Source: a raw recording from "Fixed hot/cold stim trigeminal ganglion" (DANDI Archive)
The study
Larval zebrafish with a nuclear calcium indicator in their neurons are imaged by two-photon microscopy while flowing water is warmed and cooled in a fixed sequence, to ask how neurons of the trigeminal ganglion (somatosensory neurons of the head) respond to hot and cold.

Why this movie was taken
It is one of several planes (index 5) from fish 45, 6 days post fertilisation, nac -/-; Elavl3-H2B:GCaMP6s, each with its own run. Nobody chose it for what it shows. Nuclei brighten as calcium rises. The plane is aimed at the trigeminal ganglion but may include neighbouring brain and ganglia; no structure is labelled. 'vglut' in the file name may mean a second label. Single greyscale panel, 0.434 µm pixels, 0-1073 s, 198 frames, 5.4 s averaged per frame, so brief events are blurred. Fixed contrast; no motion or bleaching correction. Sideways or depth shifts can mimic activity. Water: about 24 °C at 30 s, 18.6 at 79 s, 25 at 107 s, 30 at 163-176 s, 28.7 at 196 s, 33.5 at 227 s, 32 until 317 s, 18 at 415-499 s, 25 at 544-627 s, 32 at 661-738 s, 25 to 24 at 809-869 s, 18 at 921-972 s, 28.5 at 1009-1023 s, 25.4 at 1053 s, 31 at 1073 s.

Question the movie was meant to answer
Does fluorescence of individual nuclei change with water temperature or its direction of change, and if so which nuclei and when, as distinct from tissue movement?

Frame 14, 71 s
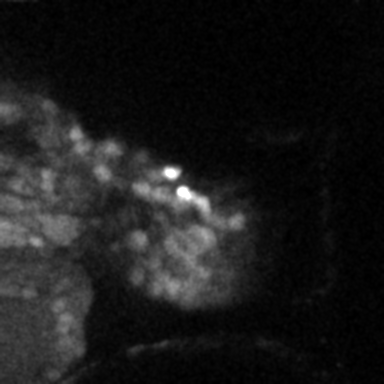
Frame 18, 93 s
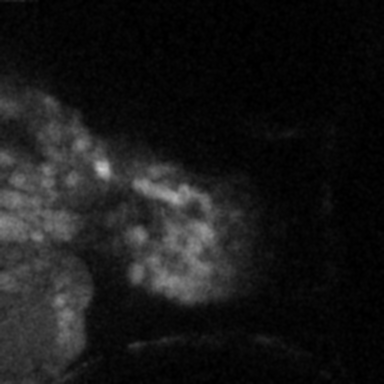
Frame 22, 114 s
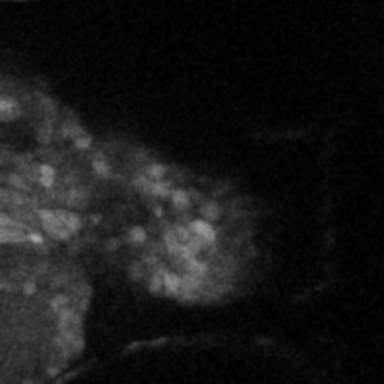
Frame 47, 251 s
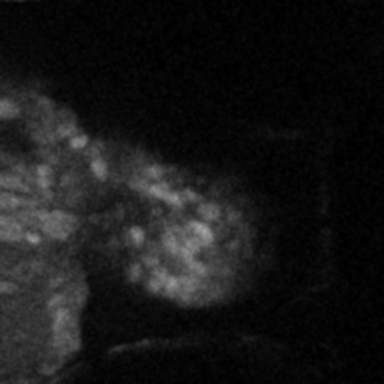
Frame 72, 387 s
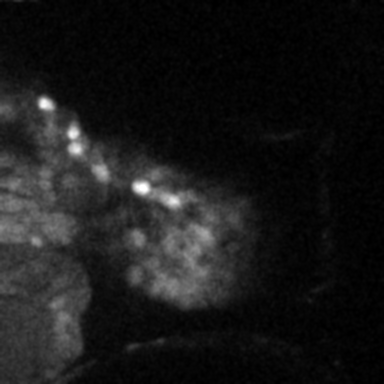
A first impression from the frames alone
Two nearly identical cooling ramps recruit different margin neurons. Seen: in the first cooling (about 24 to 18.6 °C) the upper and lateral nuclei light up strongly, while the innermost and middle ones change little. In the third (about 24 to 18 °C over a similar time) the middle and innermost nuclei dominate and the upper position stays dim at 937-948 s. The second cooling, from 32 °C, starts with the innermost and middle nuclei and adds the upper one only in the hold. Positions match across cycles, so this goes beyond unknown identity. Inference: thermal history, adaptation or habituation may change which cells are recruited, making the population response history-dependent. A depth offset between cycles is the main rival.

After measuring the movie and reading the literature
Similar cooling ramps light up different head neurons
In one imaged slice of one young zebrafish, two nerve-cell nuclei that lit up strongly in a first cooling stayed dark in a similar third cooling while four others gained, but the cause is untested and the loss did not recur in the neighbouring slice.

No available movie can test cause: each run holds one cooling of each kind, without repeats or a z-stack.

The question is whether cold-responsive nuclei at the margin of this zebrafish ganglion are recruited alike by two similar coolings. In this movie they are not. With depth-matched frames only, 2 of 23 responsive spots, the upper and lateral nuclei, fall from 0.79 and 0.87 to 0.00 and 0.04, and 4 of 23 gain at least threefold; amplitudes are uncorrelated (0.03). The count depends on threshold and matching. The ramps are alike, but the third ends in a cold hold, and the innermost nucleus was weakly active in the first (0.55).

Depth is unlikely but not excluded. Third-cooling frames match upper-bright frames of the second cooling at about 0.90, as well as those match one another. Against this, first and third coolings are less alike at the margin (0.767 against 0.88-0.93), the third is less like the 141 and 223 s flash frames than the first is, and the resting upper nucleus is too dim to see.

The display cannot easily have made this. Averaging 5.4 s blurs brief events but not minute-long responses, the gamma was undone, clipping affects only peak size, and one fixed contrast was used. A single optical section with smoothing could merge stacked nuclei, which remains a risk for identity.

History-dependence is an inference. For it, onsets shift in order in the two lost cells, and spots gaining by the third cooling occur in all four testable replicates (5 of 12, 3 of 5, 6 of 16, 6 of 13). But those counts are not depth-matched and include the longer cold hold. Strong losses are 0 of 6 in the adjacent plane, 1 of 2 in plane 2, 2 of 10 in fish 79 and 7 of 13 in poorly matched fish 48; the adjacent plane and fish 79 correlate at 0.71 between coolings.

Two of my earlier arguments failed. A nucleus at the upper position seemed to follow the reverse order in the plane-4 run, but its silent first cooling lies at a depth poorly matched to where the upper nucleus is visible (0.50). And bursting at constant cold appears in only 8 of 78 spots, so it is not a general mechanism.

I favour unreliability or run-down of a few near-threshold cells (about 45%) over thermal history (27%) or residual depth (18%). The nearest opened paper found mouse cold neurons stable to repeats; cold-channel adaptation is known. What is new is one movie's change of recruited cells. Repeated ramps with and without prior warming, imaged in volume, would decide.

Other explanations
1. Thermal history (some cells adapt, others sensitise), about 27%. For: ordered onsets in 2 of 2 lost cells; gains exceed losses in 3 of 4 replicates. Against: plane 4 and fish 79 amplitudes correlate at 0.71 between C1 and C3; losses are not general. Order, time and warming are confounded.
2. Residual depth shift or vertically stacked nuclei, about 18%. For: lower C1-C3 fingerprints (0.767 margin), resting upper nucleus too dim to identify, C3 less like the 141 s and 223 s flash frames (0.63, 0.61) than C1 is (0.75, 0.72). Against: C3 matches C2 upper-bright frames at about 0.90, and the losses survive depth matching.
3. Bleaching or damage, about 5%. For: no upper-nucleus event after 530 s (max 0.16). Against: its rest falls only 0.121 to 0.107 and others gain.
4. Unequal stimulus, about 5% alone: the C3 hold may explain some gains in every movie, but not the losses.

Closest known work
Nearest opened: PMC6397562, in vivo GCaMP3 in mouse DRG. Same: cold neurons with individual thresholds, adapting or graded, plus late responders in prolonged cold. Differs: repeated stimulation left maximal fluorescence unchanged and most cells kept the same threshold; mouse, colder. Left as new: a possible change of recruited cells across similar mild coolings in a larval zebrafish ganglion, seen in one movie.
PMC7153793 (opened in passages): Ca2+/PIP2-dependent TRPM8 adaptation and behavioural adaptation to holding temperature. Same: history-dependent cold sensitivity. Differs: channel and behaviour, not recruitment; teleosts may lack trpm8 (recalled, untested).
PMC11058805 (opened in passages): awake mouse DRG; repeated mechanical stimulus recruits the same cells. Differs: mechanical, mouse.
Not opened, abstract only: PMC4591370 (model of cold endings); PMC9522796 (spontaneous trigeminal activity).

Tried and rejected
Withdrawn from the first version: the claim that the upper nucleus follows the reverse order in the plane-4 run. A nucleus within about 1 px is silent, on, on there, but plane-4 C1 frames match frames where the upper nucleus is visible in plane 5 at only 0.50, against 0.71-0.73 for plane-4 C2 and C3, so its C1 silence may be depth; on its own run's scale, plane-4 C1 ramp frames reach 0.81-0.84 against a within-bright 5th percentile of 0.841. Identity also unproven.
Withdrawn: intermittent bursting as the general mechanism (8 of 78 spots).
Neighbour brightness as an in-plane check: 0.35 to 0.27 in C3, contaminated by the upper nucleus.
Depth principal components: the second shifts over the run; matched frames used instead.
Plane 0: C1 registration clipped at 10 px.

